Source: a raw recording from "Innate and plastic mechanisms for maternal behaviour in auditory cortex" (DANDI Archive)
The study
The authors image calcium in excitatory or inhibitory neurons of the auditory cortex of female mice while playing pure tones, pup distress calls, and calls morphed to be faster or slower. They ask how much cortical sensitivity to pup calls is innate, and how experience with pups and oxytocin shape it.

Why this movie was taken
It is one of many recordings, not chosen for what it shows. This C57BL/6 pup-naive virgin was never co-housed with pups; she is a control for hearing calls under the microscope on three consecutive days, and this is day 2. Calls with altered inter-syllable intervals were played, but sound times are not stored, so no brightness change can be matched to a sound. One grey panel shows excitatory neurons in vivo; a cell brightens as calcium rises with firing. The indicator's name and the scale are not recorded. The clip is an excerpt (raw frames 505-738 of 1220): 232 frames, about 0.26 s apart, about 59 s, with time counted from the clip's start. A 3-frame running mean (0.8 s) and slight smoothing blur fast events. Contrast is fixed; motion and bleaching are uncorrected.

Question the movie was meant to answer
Do excitatory neurons in a pup-naive female's auditory cortex change activity while tempo-morphed pup calls are played, and which cells, when and how strongly?

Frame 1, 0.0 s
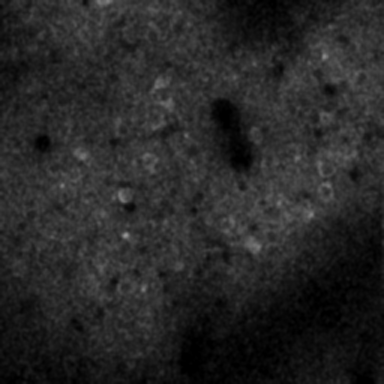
The excitatory neurons of this pup-naive female's auditory cortex sit in a felt of their own dendrites and axons, and a calcium indicator reports their firing. Spikes open voltage-gated calcium channels, the indicator brightens, and pumps and buffers then clear the calcium, typically over about a second in cortex, so brightness follows bursts better than single spikes. Inputs from thalamus and neighbouring cortex drive these cells, while local inhibition, unlabelled here, usually keeps firing sparse. The experiment asks which cells respond to pup calls with altered rhythm before any maternal experience.

At this moment the network looks mostly near rest, though one frame cannot separate resting calcium or indicator level from activity. Several somata appear as faint rings, as expected when indicator fills the cytoplasm but not the nucleus, and they barely stand out from the diffuse neuropil. One round cell beside a small dark gap is filled throughout; it may be active, or may simply carry much indicator, some of it in the nucleus. A compact spot near it could be a process or the cap of a soma. The elongated dark gap is probably a blood vessel, which excludes indicator; the broad dark margin is perhaps shadowed by surface vessels, so silence there is uninformative.

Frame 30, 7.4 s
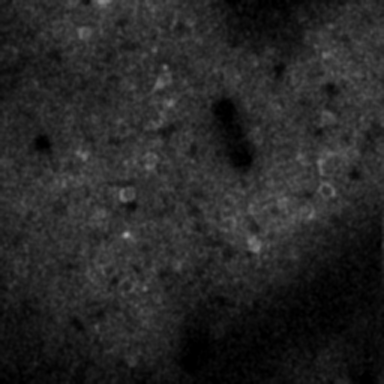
One excitatory cell probably fired a burst while its neighbours stayed quiet. The compact spot below the round cell flared between 2.6 and 3.6 s, was fading by 4.9 s and was near its starting level by 6.1 s. This fast rise and slower fall fit calcium entering through voltage-gated channels during spikes, then being cleared as the indicator releases it. A dimmer halo beside the core brightened too, so the spot may be a dendrite or soma cap above a slightly deeper cell body. A focus shift is unlikely, since nearby cells did not brighten together.

Near the right edge, part of one soma's rim brightened around 6.1 s and faded by 7.4 s, probably a briefer, weaker event. A soma near the upper left became visible by 6.1 s and remained so, through activity or tissue movement. The round cell now shows a dimmer centre, so its earlier filled look probably reflected focal plane, and its steadiness favours high indicator content over firing. Such staggered, sparse activity could be sound-driven or spontaneous.

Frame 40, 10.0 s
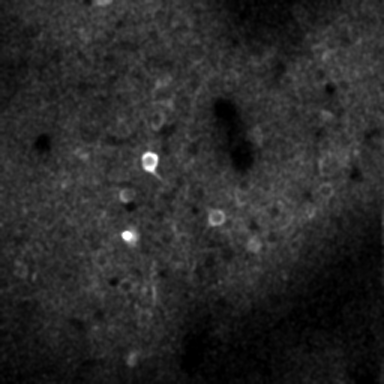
Several excitatory cells have now become active one after another, and much more strongly than before. The compact cell below the round one began to rise by 8.2 s, was intensely bright by 8.7 s and has stayed so. Its earlier event was already waning about a second after its peak, so this plateau probably reflects repeated spiking that brings calcium in as fast as it is cleared, although saturation may hide any decline.

A second soma, above the round cell, climbed steadily from about 8.4 s, then jumped between 9.7 and 10.0 s, lighting its cytoplasm around a dimmer nucleus along with a thin process, probably a dendrite. The slow ramp before the jump could be a few spikes building up to a burst. A third, toward the dark margin, emerged around 9.5 s and was still brightening. The round cell and most neuropil barely changed, which argues against a general rise in excitation.

Shared input or local recurrent excitation could explain the clustering. Small movements may account for some fainter changes, such as the fading upper-left soma, but cannot easily explain the strong, staggered rises.

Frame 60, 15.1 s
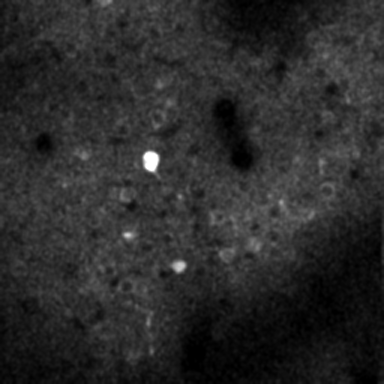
The active excitatory cells fire in bouts that now partly coincide. The cell above the round one filled to the display limit by 10.2 s, its processes lighting too, dipped around 13.1 s and was full again by 13.6 s. The compact cell did something similar: after a peak at 10.5 s it lost about two thirds of its added signal by 13.1 s, then rebounded to a second, smaller peak at 13.8 s before fading. Renewed spiking before the earlier load was cleared explains both rebounds. A new cell below these appeared at about 13.8 s and has stayed bright since 14.3 s. Three separated cells gaining calcium within about a second suggests shared input or local recurrent excitation, though three events could coincide by chance.

Other bouts stand alone. The cell toward the dark margin fell by 10.8 s, then fired again and somewhat more strongly at 12.3 s before fading. A compact structure beyond the vessel flashed between 11.3 and 11.8 s and was nearly back to rest by 13.3 s, probably an active process or the cap of a soma. Most neighbours remained quiet, consistent with sparse recruitment.

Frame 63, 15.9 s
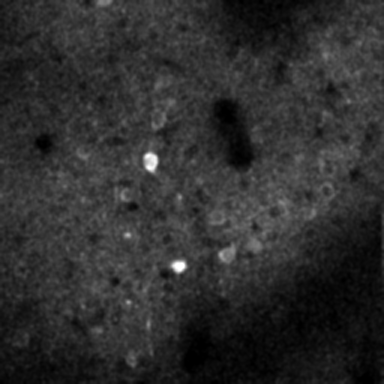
The newest active cell, lowest of the three brightest, probably fired again, this time within a broader rise in calcium across the tissue. It held roughly steady until 15.6 s, then neared the display limit by 15.9 s, as expected if fresh spikes added calcium to a load not yet cleared. Meanwhile the neuropil, the felt of dendrites and axons, has brightened since about 14.5 s, by roughly a fifth around this cell and a tenth farther up. Neuropil calcium pools the processes of many neurons and in visual cortex is coherent over at least 200 µm (PMC5519560), so a wave of shared input is the likeliest reading. The vessel and dark cell profiles keep their places, which makes a depth shift less likely, though a small one remains possible.

A triangular soma by the dark margin joins in, rising several-fold since 14.8 s with a short process, and a small spot below the lower cell lights up. The upper cell runs the other way: it lost its uniform fill, its centre reappeared and its process faded, so calcium entry has fallen behind clearance. The compact cell shrank to a small dim core, continuing its decline.

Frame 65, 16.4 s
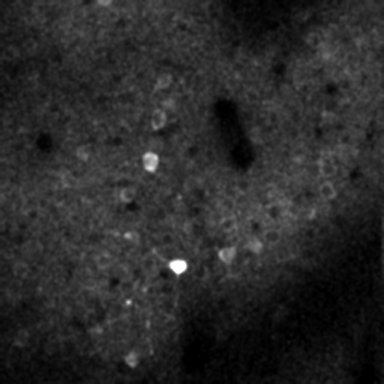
The lowest active excitatory cell is still being driven hard, and its calcium signal now extends into its processes. Its soma reached the display limit over a wider, more angular outline by 16.1 s, and by 16.4 s one thin process ran toward the compact cell and a fainter one ran the opposite way. Spikes travelling back into dendrites could open calcium channels there, as shown in other cortical neurons; the fainter process might instead be the axon. The processes stand out as the surrounding neuropil begins to fall from its 15.9 s crest, so this cell's firing outlasts the wider wave.

Others are still loaded with calcium. The triangular soma by the dark margin remains near its peak, and the small spot below the lower cell reaches its brightest, probably a swelling on an active process. The upper cell keeps recovering: it dims steadily around a still darker centre while keeping its outline, so clearance outpaces calcium entry. The compact cell's core stayed dim, with a faint soma-like patch beside it. Most other neighbours showed no clear activity.

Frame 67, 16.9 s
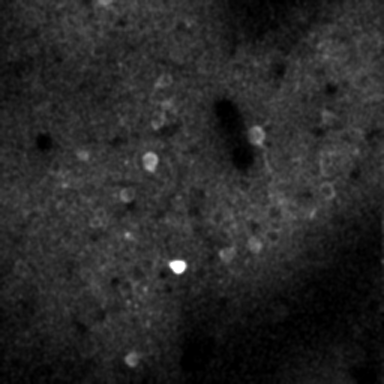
A new excitatory cell, pressed against the side of the blood vessel, has probably just fired. It was indistinguishable from neuropil at 16.6 s, but by 16.9 s its cytoplasm stands out around a dimmer nucleus, at about twice its earlier brightness, and a thin process, probably a dendrite, runs from it alongside the vessel. Such a sudden rise fits a burst opening calcium channels in soma and dendrite, and the averaging may understate its size. Tissue movement could also bring a cell into the plane, so its persistence or decay matters, but the vessel beside it keeps its outline.

The cell fires as the wider wave ends: the neuropil is back near its level before the wave, and the triangular soma by the dark margin and the small spot below the lowest cell are both fading. Its timing therefore does not match that shared input.

The lowest cell stays at the display limit although its process has faded from view. Thin processes often clear calcium faster than the soma because they have more membrane for their volume; a slight loss of focus would look the same. The upper cell dims further, consistent with continued clearance.

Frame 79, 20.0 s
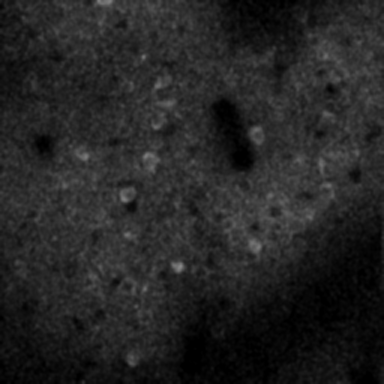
The burst of activity is ending: all three recently active excitatory cells are clearing calcium, and no comparably strong event has replaced them. The cell beside the vessel did fire, probably as one short burst. It rose to about four times its resting brightness by 17.4 s, along with its process and a fainter one on the opposite side, lost half of that gain in about a second, and is now a weak ring. Because that ring remains after the signal fell, the soma was in the plane, so movement alone no longer explains its rise.

The lowest cell left the display limit more slowly, fading over about 3 s to a small dim patch, as expected after prolonged spiking left a larger load, perhaps with some residual firing. The upper cell has settled to a faint ring, and the triangular soma by the dark margin had largely faded by 17.7 s.

The neuropil rises again briefly around 18.9 s, by less than a tenth over most of the field, and a ring beside the lowest cell stands out at that moment only. A weaker pulse of shared input could explain both. Without sound times, the lull cannot be tied to a gap between calls.

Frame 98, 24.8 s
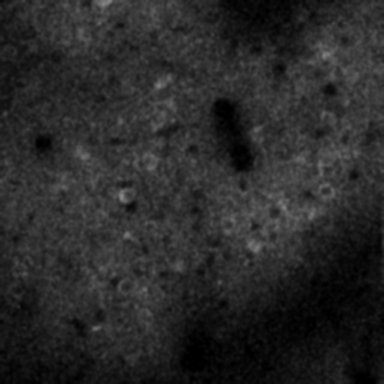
The excitatory network has stayed near rest for almost five seconds: no soma shows a strong new burst, and the neuropil holds a steady low level until about 24 s. The clearest calcium-like change is a decline. The small bright patch between the compact cell and the dark margin, the remnant of the lowest active soma, fades gradually to near background by about 23.3 s, as expected if pumps and buffers are removing calcium without fresh spikes.

The vessel-side cell finishes its own decay by about 21.8 s, then regains roughly a third of its brightness by 22.5 s and fades slowly again. One or a few spikes could do this, since isolated single spikes are mostly missed in population imaging (PMC8060029) and only small rises would be expected; a slight movement cannot be excluded. The round cell persists as an uneven ring, still favouring high indicator content.

The quiet may be starting to lift. By 24.8 s the neuropil is about a tenth brighter than during the lull, and a short streak low in the field, probably a process, has appeared with it.

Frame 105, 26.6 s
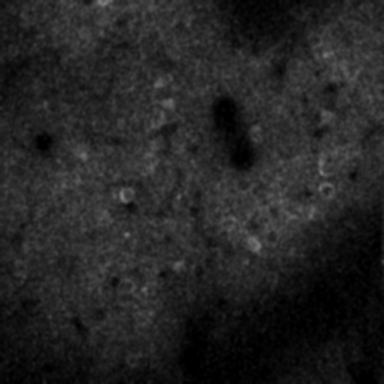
The five-second lull ends with a wave of activity across the network. The neuropil rises from about 24.5 s to a crest near 25.3 s, roughly a fifth above its resting level and over almost the whole field, then is back at rest by 26.6 s. Such a brief, widespread rise fits many axons and dendrites taking up calcium together, probably from shared thalamic or cortical input. The dark cell profiles and vessel stay in place, which makes a focus change the weaker explanation.

One soma is recruited visibly. The cell between the compact cell and the dark margin, where the patch faded earlier, nearly doubles its brightness by 25.6 s, then fades to a dim patch by 26.6 s, as expected when a short burst stops and clearance takes over. Two thin processes lower down also brighten: the short streak already present and a longer upright process that lights up between 24.8 and 25.1 s, both gone by 26.1 s. No link to the active cell is visible, so their parent somata may lie outside the plane. Most somata gain little more than the neuropil around them, so the wave is probably mostly subthreshold or carried by axons and dendrites.

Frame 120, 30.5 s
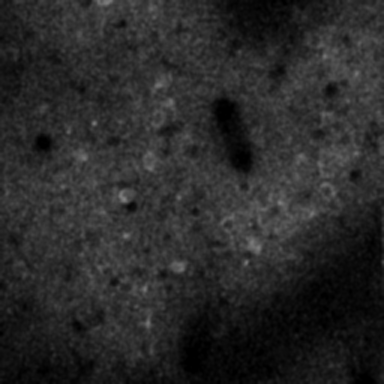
The excitatory network stays near rest for most of this interval, and then activity begins to build again at its end. The neuropil shows only a small, brief rise near 28.7 s until it starts to climb at about 30 s, reaching nearly a tenth above its recent level by 30.5 s. The soma between the compact cell and the dark margin stays dim through 29.7 s, then is about half as bright again by 30.5 s, broader and with a soma-like outline. A second burst at this site, about five seconds after the last and again with a neuropil rise, suggests that this cell responds to the input driving the wider network.

Thin structures join at the same moment: the upright process lower down, a point well above the round cell toward the left edge, one beside the round cell, and one below the soma by the dark margin. They are probably dendrites or axons taking up calcium with the same wave. The vessel-side soma keeps its brightness but is harder to see because the neuropil around it has brightened. The round cell and the soma by the dark margin show no convincing burst.

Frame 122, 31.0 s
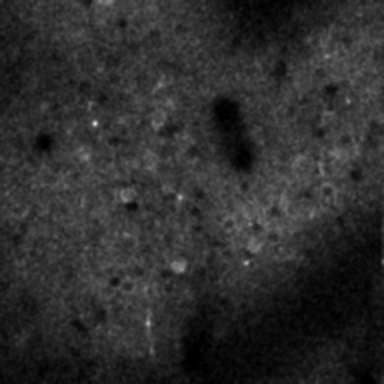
The active soma between the compact cell and the dark margin is probably still firing: it fills and brightens further through 30.7 and 31.0 s instead of starting to decay. Continued spiking could keep calcium entry ahead of clearance. It does so inside another wave across the network, as the neuropil reaches about a fifth to a quarter above rest around 31 s, slightly more than in the wave near 25 s.

Fine processes brighten over the same half second. The upright process lower down sharpens and extends. Three small points strengthen sharply in place: one well above the round cell, toward the left edge, which doubles, one beside the round cell, and one below the soma by the dark margin. They may be dendrites crossing the plane end-on, as apical dendrites of deeper pyramidal cells often do, or axonal swellings. Their timing, shared with the neuropil, favours common input.

The round cell and the ring between it and the vessel hold their brightness; they look weaker only because the neuropil around them is brighter. Since they neither vanish nor dim, a depth shift is a less likely cause of the wave, and they appear not to be strongly recruited by it.

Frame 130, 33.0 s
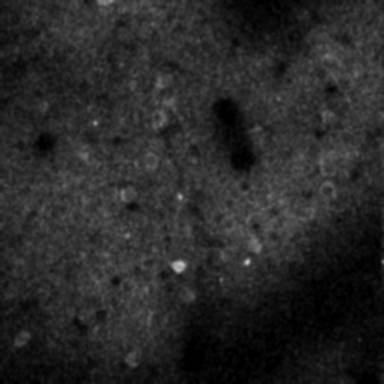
The excitatory soma between the compact cell and the dark margin probably stopped firing briefly, then fired a stronger burst. It dims from 31.2 s to a faint patch by 31.7 s, as expected when clearance overtakes calcium entry, stays low through 32.3 s, then brightens sharply by 32.8 s and further by 33.0 s, beyond its earlier level. Repeated bursts at this site favour one intermittently active neuron over a process drifting through.

The wider wave is subsiding more slowly. The neuropil falls from its crest near 31 s but lingers above rest, with a shoulder around 32.5 s, so the second burst may ride on a weaker second pulse. The points follow in different ways: the left one falls by 32.0 s and partly recovers by 32.8 s, the one beside the round cell holds near its peak until about 32.5 s, and the one near the dark margin plateaus from 31.5 s, then eases. One shared input with different local clearance, or separate parent neurons, could produce this.

A dim soma just below the active cell brightens gradually to a peak at 32.5 s, as its neighbour begins to fire, and two low somata on the left emerge. These may be weak recruitment, though a small movement is possible. The round cell changes little.

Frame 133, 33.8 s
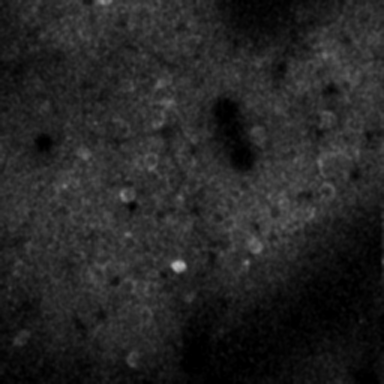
The excitatory soma between the compact cell and the dark margin holds a high calcium load for most of a second, so its latest burst is probably only just ending. It reaches its fullest at about 33.3 s and has lost about a fifth of its added signal by 33.8 s, while its dimmer centre becomes less distinct. Slow release of calcium by the indicator could help sustain this, or a few further spikes.

The wider wave is over. The neuropil returns to rest by 33.8 s, the three small points fade with it, the left one quickly and the other two more gradually, and the dim soma below the active cell fades too. Their joint decline, after rising in the same wave, fits calcium clearing from processes that were driven together. The vessel-side soma, the round cell and the soma by the dark margin look crisper mainly because the surrounding neuropil is darker; none gains calcium.

Strong activity is again confined to one cell, whose burst peaked after the neuropil had already started to fall.

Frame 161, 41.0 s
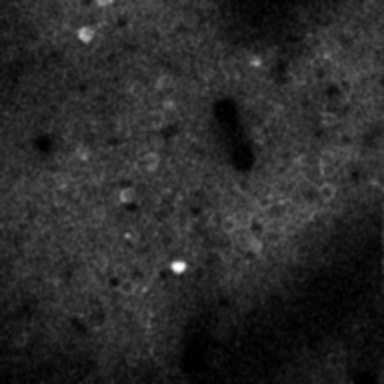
The excitatory network moves from near-quiet into a second cluster, which opens with several cells firing almost together. The soma between the compact cell and the dark margin does not simply clear its load: it fades by 34.7 s, fires again at 35.3–35.8 s, then falls to near rest by 38.7 s. The vessel-side cell and its process light up abruptly at 37.1 s and are fading by 37.9 s, a short burst.

Between 38.1 and 38.7 s the soma at the upper left, with a dendrite-like process, and the compact structure above and right of the vessel rise steeply in step, both peaking at 38.9 s. The round cell, steady until now, nearly doubles its brightness by 38.9–39.2 s and is dim again by 40 s. It can therefore fire, and its steadiness reflected silence or undetected spikes. The soma near the dark margin follows, from 39.0 s to the display limit by 39.7 s with a thin process below, and remains very bright. Two points above the vessel flash around 39.9 s.

The neuropil does not rise at 38.5 s, so these widely spaced cells probably share selective input or recurrent links rather than a general wave. By 41.0 s a broader neuropil rise is beginning.

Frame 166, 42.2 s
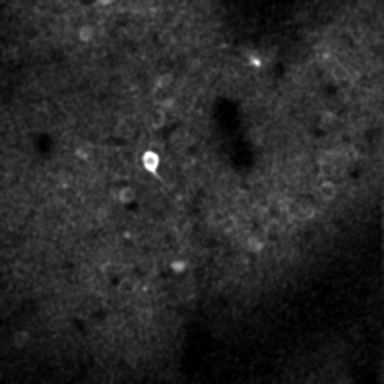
The soma between the round cell and the vessel fires a strong burst as the previously dominant neuron clears its calcium. It was a faint ring through 41.7 s, lit up by 42.0 s with a short tapering process, and reached the display limit by 42.2 s. Because its ring was already in the plane and the round cell barely changed, calcium entry during spikes explains this jump better than movement. The dimmer nucleus fits an indicator held mainly in the cytoplasm; the process could be a dendrite or the axon.

The burst comes just after another network wave: the neuropil peaks near 41.5 s, about 15% above its level before and after, and a soma toward the dark margin brightens briefly with it at 41.7 s. The compact structure above and right of the vessel rekindles at 42.0–42.2 s, together with the bursting soma, so shared input is possible, though two sites are weak evidence.

The cell near the dark margin fades steadily from 41.0 s and the upper-left soma also dims, as expected once clearance outpaces entry. Both decline even while the neuropil rises, so this wave does not re-excite them.

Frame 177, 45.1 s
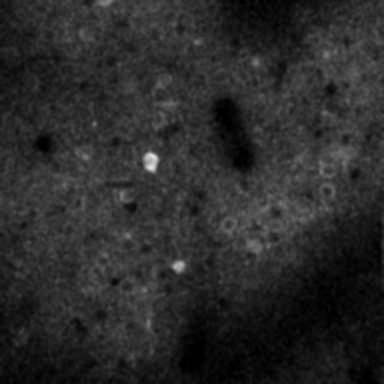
The soma between the round cell and the vessel probably fires in two bouts before starting to clear its calcium. It fills to the display limit by 42.8 s, dims slightly at 43.3–43.5 s, and refills by 44.0 s with its process distinct again. Renewed spiking best explains that rebound, since the neuropil stays at rest through it. By 45.1 s it is clearly dimmer and the process is lost, yet its centre stays nearly as bright as its rim; the plane may cut the soma's cap, or calcium signal in the nucleus may be decaying more slowly.

The compact structure beyond the vessel fades steadily after 42.8 s without a rebound, weakening the idea of shared drive. A thin process with a bright swelling near the right edge lights up at 44.0 s and is nearly gone by 44.5 s, perhaps a brief event in a dendrite or axon.

The soma near the dark margin clears to near rest by 43.5 s, then doubles its brightness by 45.1 s. It probably fires again, for the neuropil climbs over the same second to about 15% above rest and the upright process and the triangular soma brighten with it: another wave, which this cell joins as it joined those near 25 and 31 s.

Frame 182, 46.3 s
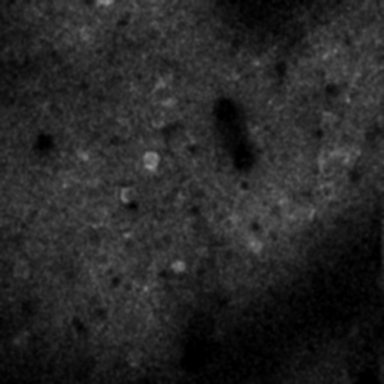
The two most active excitatory neurons are now clearing calcium together as the latest network wave passes. The soma between the round cell and the vessel dims steadily from 45.1 to 46.3 s while its full outline stays in view, so calcium clearance explains this better than loss of focus. Its rim is again slightly brighter than its centre, but the centre remains above neuropil. The soma near the dark margin peaks at 45.3 s and has lost about two thirds of its added signal by 46.3 s, so its latest burst was short.

The neuropil crests at about 45.2 s and is falling by 46.3 s; the upright process fades with it. A soma below and to the left of the round cell emerges just at the crest, at 45.3 s, is clearest at 45.6–45.8 s and is gone by 46.3 s, and a faint lower-left soma rises and falls with it. Weak firing driven by the same input is likely for at least one of them, although the first fades faster than other cells clear calcium here, so a slight movement may have sharpened its end. The round cell shows only part of its rim and no burst.

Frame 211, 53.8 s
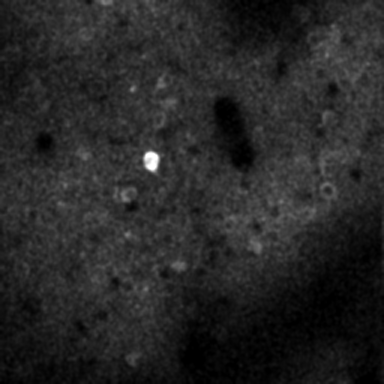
The two dominant excitatory neurons fire again, first in turn and then together, so the wind-down at 46.3 s was only a pause. The soma near the dark margin fires first: it is bright by 47.6 s, still high at 48.9 s and low by 50.2 s. The triangular soma beside it brightens at 47.9 s with a small neuropil rise, so some input is shared. Meanwhile the soma between the round cell and the vessel plateaus at 47–48 s, clears to a faint ring by 48.9 s, then jumps at 49.9 s to the display limit. A tapering process lights up with it, as does a fainter one on the opposite side, consistent with spikes invading its dendrites. Separate thin processes beside the vessel appear only then; they may be its branches, but no continuous link shows.

The lower soma fires again during that bout, more than doubling its brightness from 50.2 to 52.0 s, nearly matching its 47.9 s peak, and the triangular soma again rises with it. Strict alternation therefore fails, which weakens the idea that one cell inhibits the other. The upper soma dims at 52.5 s and partly refills by 53.3 s, suggesting renewed spiking. Most neighbours remain quiet.

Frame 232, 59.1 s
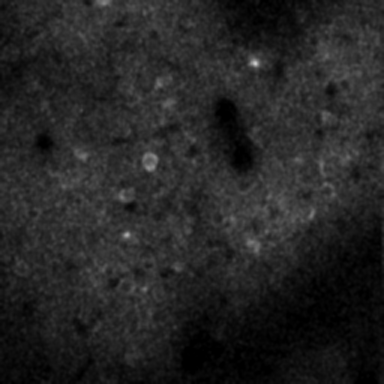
The soma between the round cell and the vessel ends its long bout and clears its calcium. It falls steeply by 54.8 s, then more slowly to a faint ring by 57.3–57.6 s, with its outline in view throughout, so clearance explains the fade better than lost focus. It regains about a third of its brightness by 58.7 s and holds it; weak renewed firing is likelier than a depth shift, because the neuropil and neighbouring rings do not change.

Activity is now small and scattered. The compact structure above and to the right of the vessel brightens by 54.8 s, fades by 56.3 s, then flares more strongly at 58.4 s beside a thin streak, and is dimming by 59.1 s. Its recurrence suggests an intermittently active process or soma cap. A point well above the bright soma, still faintly lit at 54 s, flashes strongly around 57.3 s, perhaps an axonal or dendritic swelling. The soma near the dark margin rises slightly at 56.3 s with a small neuropil rise, then returns to rest. The compact cell's remnant brightens from 58.4 to 59.1 s, possibly a weak new event.

The excerpt therefore ends with sparse, staggered firing, but cannot show whether calls drove it.

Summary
Excitatory neurons of the auditory cortex integrate thalamic and cortical input. Spikes let in calcium, which the indicator reports until the cell clears it, here losing half a brief peak in about a second. Most somata stayed near neuropil brightness while a few fired in bouts. The compact cell flared at 2.6–3.6 s and from 8.2 s, with a rebound at 13.8 s. The soma between the round cell and the vessel ("upper") followed at about 10–16 s, then the soma between the compact cell and the dark margin ("lower") at about 14–19 s. The vessel-side cell fired briefly near 17 s.

After a lull at 20–24 s, the lower neuron fired near 25.5, 31, 33.3 and 35.6 s, strongly at 39.7–41 s, then near 45.3, 47.9 and 52 s. The upper-left soma, the round cell and a compact structure beyond the vessel fired almost together at 38.4–39.2 s. The upper neuron returned at 42–44 s and 50–54 s.

Beneath these bouts the neuropil itself rose and fell across the field, most clearly near 16, 25, 31, 41.5 and 45 s, by roughly 10–30% of the displayed signal for one to three seconds. Dark cell profiles and the vessel kept their places and some somata did not change, so waves of population activity are likelier than movement, though small depth shifts cannot be excluded.

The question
The movie answers this partly. Some excitatory neurons clearly change activity: the lower neuron is at the display limit at 16.4 and 39.7 s but near rest at 38.7 and 59.1 s, and the upper one saturates at 10–15, 42–44 and 50–53 s and is a faint ring at 41 s. The round cell nearly doubles once, at 39 s. Peak sizes are only lower bounds where the display saturates, and brightness does not give spike counts. Whether calls or their tempo drove any bout or wave is not answered at all, since sound times are missing and spontaneous activity would look the same. Nor can this excerpt show an effect of maternal experience or repeated exposure.

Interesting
1. The neuropil waves recur every few seconds, and some cells follow them: the lower neuron, the triangular soma by the dark margin and several fine processes rise with them more than time-shifted traces would, whereas the upper neuron and round cell do not. Neuropil pools the processes of many neurons and is coherent over at least 200 µm in visual cortex (PMC5519560). Similar waves appear in another recording of this field that day. I am fairly confident they are neural. Aligning them to sound times, with a calcium-insensitive co-label to exclude movement, would show whether they are call responses.

2. The lower neuron preceded the upper by about 2.5–3 s near 39–42 s and 47–50 s, but followed it in the first cluster, fired alone in most waves, and fired during the upper's last bout. Over the whole excerpt their brightness is essentially uncorrelated, so apparent alternation is probably chance. The lower neuron instead tracks the triangular soma. Long recordings with shuffled event times would test coupling, and stimulating one cell while imaging the other would test cause.

3. The round cell is visible throughout but fires detectably only once here, yet in the other recording from the same day a cell at its position stays bright for about 13 s. It is therefore a working neuron that was mostly silent in this minute, not one damped by its indicator. Whether it prefers particular calls or depends on brain state needs sound times and behaviour.

